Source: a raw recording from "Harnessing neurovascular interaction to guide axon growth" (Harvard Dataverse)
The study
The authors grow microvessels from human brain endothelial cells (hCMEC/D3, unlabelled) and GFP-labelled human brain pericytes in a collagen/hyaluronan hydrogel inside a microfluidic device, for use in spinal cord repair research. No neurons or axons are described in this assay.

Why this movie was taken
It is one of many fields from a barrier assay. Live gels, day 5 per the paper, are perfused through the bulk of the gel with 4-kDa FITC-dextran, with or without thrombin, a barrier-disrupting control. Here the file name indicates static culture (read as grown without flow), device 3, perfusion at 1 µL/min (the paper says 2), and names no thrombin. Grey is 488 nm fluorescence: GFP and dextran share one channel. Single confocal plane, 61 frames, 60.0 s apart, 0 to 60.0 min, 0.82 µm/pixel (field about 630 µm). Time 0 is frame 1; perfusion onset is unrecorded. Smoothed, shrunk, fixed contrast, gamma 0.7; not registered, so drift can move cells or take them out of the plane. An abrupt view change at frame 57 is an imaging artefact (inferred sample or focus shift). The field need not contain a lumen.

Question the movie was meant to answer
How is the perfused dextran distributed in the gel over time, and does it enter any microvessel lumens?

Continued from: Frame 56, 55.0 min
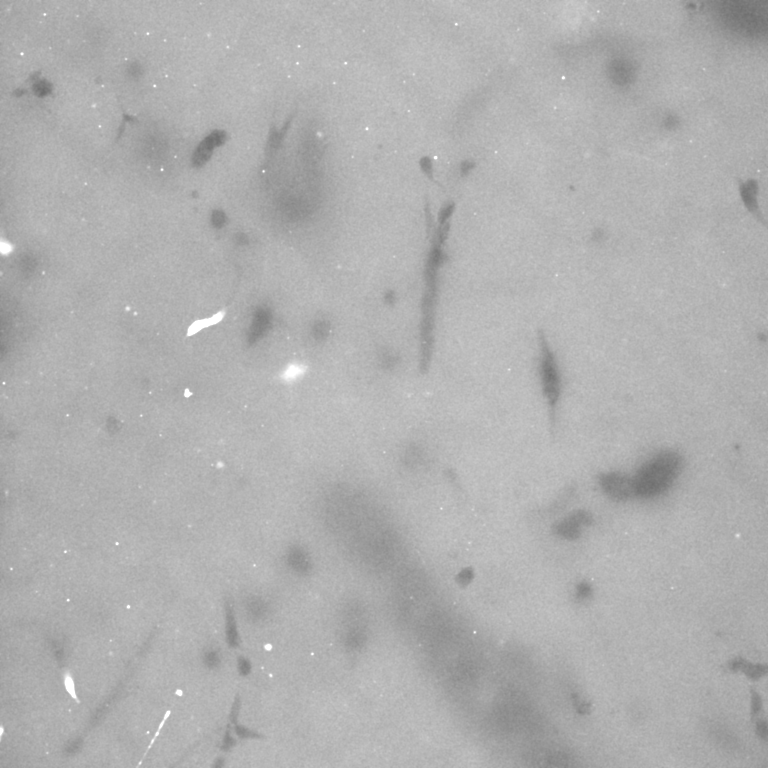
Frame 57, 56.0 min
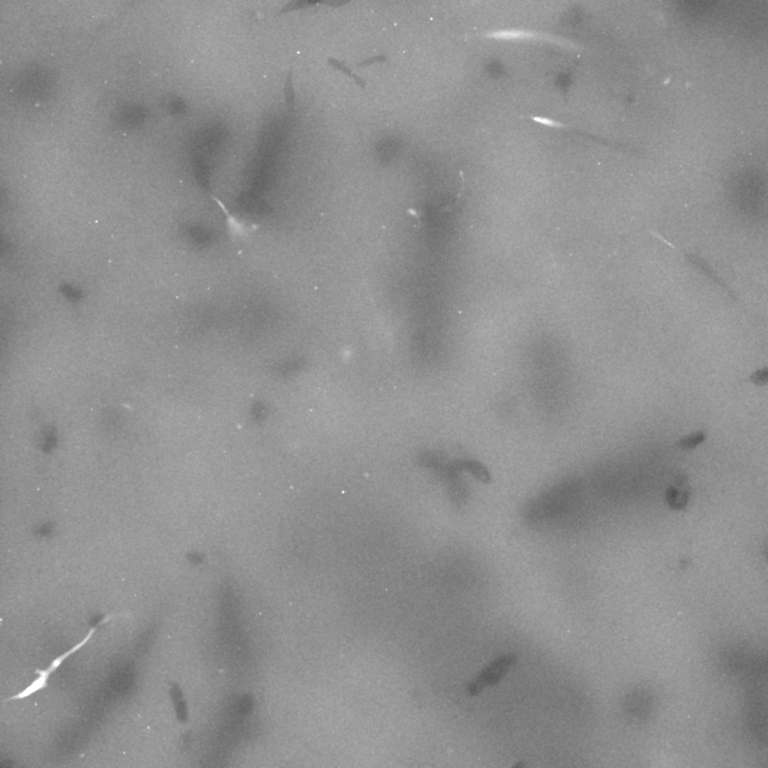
The cells have not rearranged. A different layer of the gel is now in view: within one minute the forked cell, the horseshoe and the right-hand spindle blur into shadows near their former positions, while other cells come into focus. This points to a mainly axial jump, so the lost pericytes are probably out of plane, and the dimmer matrix cannot be read as dextran washout.

The newly visible pericytes include one at lower left, spanning about 120 µm with a branched body and long process. Two GFP-positive cells or processes at upper right lie end to end with thin unlabelled ones, possibly pericytes aligned along endothelial cells, though contact is unproven.

The broad band becomes wider and fainter, with a sharp unlabelled cell inside its outline, supporting its position outside this plane. At right, a dark elongated body about 130 µm long may be a cord or vessel, but shows neither wall nor tracer-filled lumen.

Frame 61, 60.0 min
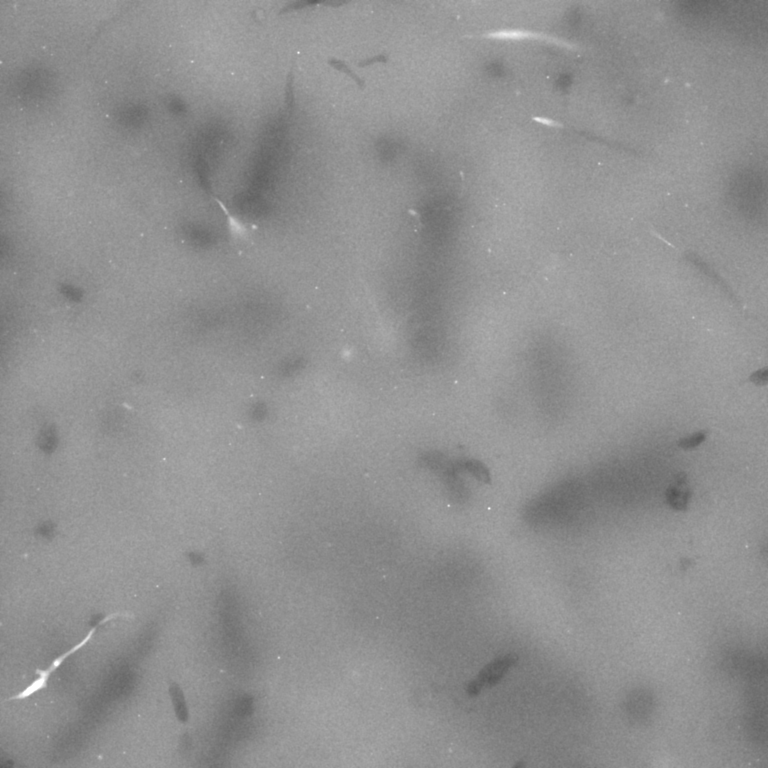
Dextran also fills this second layer of gel, and its level holds for four minutes, rising by no more than about 1%, so the near-uniform plateau is not confined to the first plane. Pore flow runs here too. Specks move together in the same direction as before, at about 27–30 µm per minute, roughly three times the speed last seen in the first layer. Flow may be faster at this depth, or the disturbance that changed the view may have partly restored it; one plane at a time cannot tell.

The pericytes hold their positions and form. The lower-left one's curved tip and an unlabelled cell's thin process at upper left look sharper, probably a small focal shift rather than outgrowth. The upper-right bright spindles still continue into dark tails. I read these as separate unlabelled cells, but each could be one pericyte whose thin process carries less GFP signal than the surrounding dextran.

The elongated body at right and the broad band remain darker than the gel, without a wall or filled core. Over the hour, dextran filled the gel from a left-high gradient to near-uniformity. No lumen entry was shown, but without a resolved lumen this field cannot demonstrate an intact barrier.

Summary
The gel models the outside of a brain capillary: unlabelled endothelial cells can form tubes, with GFP pericytes supporting them. Dextran at 4 kDa passes through the matrix pores; sealed junctions should restrict it, although hCMEC/D3 monolayers are only moderately tight (PMC7449095). At 0 min the gel was weakly filled, with more signal on the left. Tracer surged between 3 and 6 min without a sharp front, the right side trailing the left by about a minute, too short for diffusion across the field. The gradient was nearly gone by 14 min, and the gel kept filling steadily to about 43 min, when the rise broke off. From about 24 min specks travelled together away from the first-filled side at about 30–50 µm per minute, direct evidence of pore flow; they slowed to about 10 by 50 min, as filling stopped. Unlabelled cells stayed darker than the gel throughout, so they took up no obvious load of dextran. A broad band about 50 µm wide, a vessel or a cord, also stayed darker. Pericytes showed no convincing migration or remodelling; slow axial drift explains their fading tips. After the view jump at 56 min, a different layer was also almost evenly filled, and its level held to 60 min.

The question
The movie answers this partly. Distribution is clear: dextran spread from a left-high gradient (0 min) through field-wide filling (5 min) to near-uniformity (30 and 54 min). The final evenness shows that the early slope was mostly real tracer, not illumination. Because perfusion onset is unrecorded and supply apparently changed near 43 min, it gives no permeability value. Lumen entry is not answered. The broad band held a constant four fifths or so of the neighbouring gel's signal from 5 to 55 min, during fast filling and plateau alike. It neither lagged nor caught up, which argues against free exchange or progressive filling, but a sealed vessel, a solid cord or a partly out-of-focus structure would all look similar. The small ring at 5 min closed into a solid mass by 22 min, and the forked cell's process was never clearly paler inside, so neither supports a filled tube. No tracer-filled lumen was shown, and no barrier was demonstrated. Frames from 56 min sample another plane, so their dimmer signal is not washout.

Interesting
1. Filling, speck speed and speck number all broke near 43 min, and two other fields of this device levelled off within minutes of it. I am fairly sure flow through the gel weakened; a pump stop, blockage or emptied supply are guesses. Specks moved at 27–30 µm per minute after the jump, so flow may have partly recovered or differ with depth. A pump log and flow beads imaged at several depths would decide.

2. Specks increased with time; some streamed while others stayed put, so the matrix traps some particles and passes others. What they are is unknown: dextran aggregates or cell-derived vesicles are possible. Few entered the broad band's outline, which hints that it excludes particles too. Filtered dextran, a cell-free gel and z-stacks through the band would test this.

3. A thin GFP-positive process near the lower-left pericyte looks beaded at 30 and 54 min but faint and smooth at 0 min. With bright fragments nearby, this could mean that a pericyte process is breaking up. Confidence is low, because it sharpened gradually along with other cells, as drift into focus would make it do. Z-stacks with a membrane dye and death markers would help.

4. At 60 min, GFP-positive spindles continue into dark tails. They could be pericytes aligned with endothelial cells, or single pericytes with uneven GFP. The alignment is clear, the identity is not; CD31 and PDGFRβ staining with z-stacks would decide.

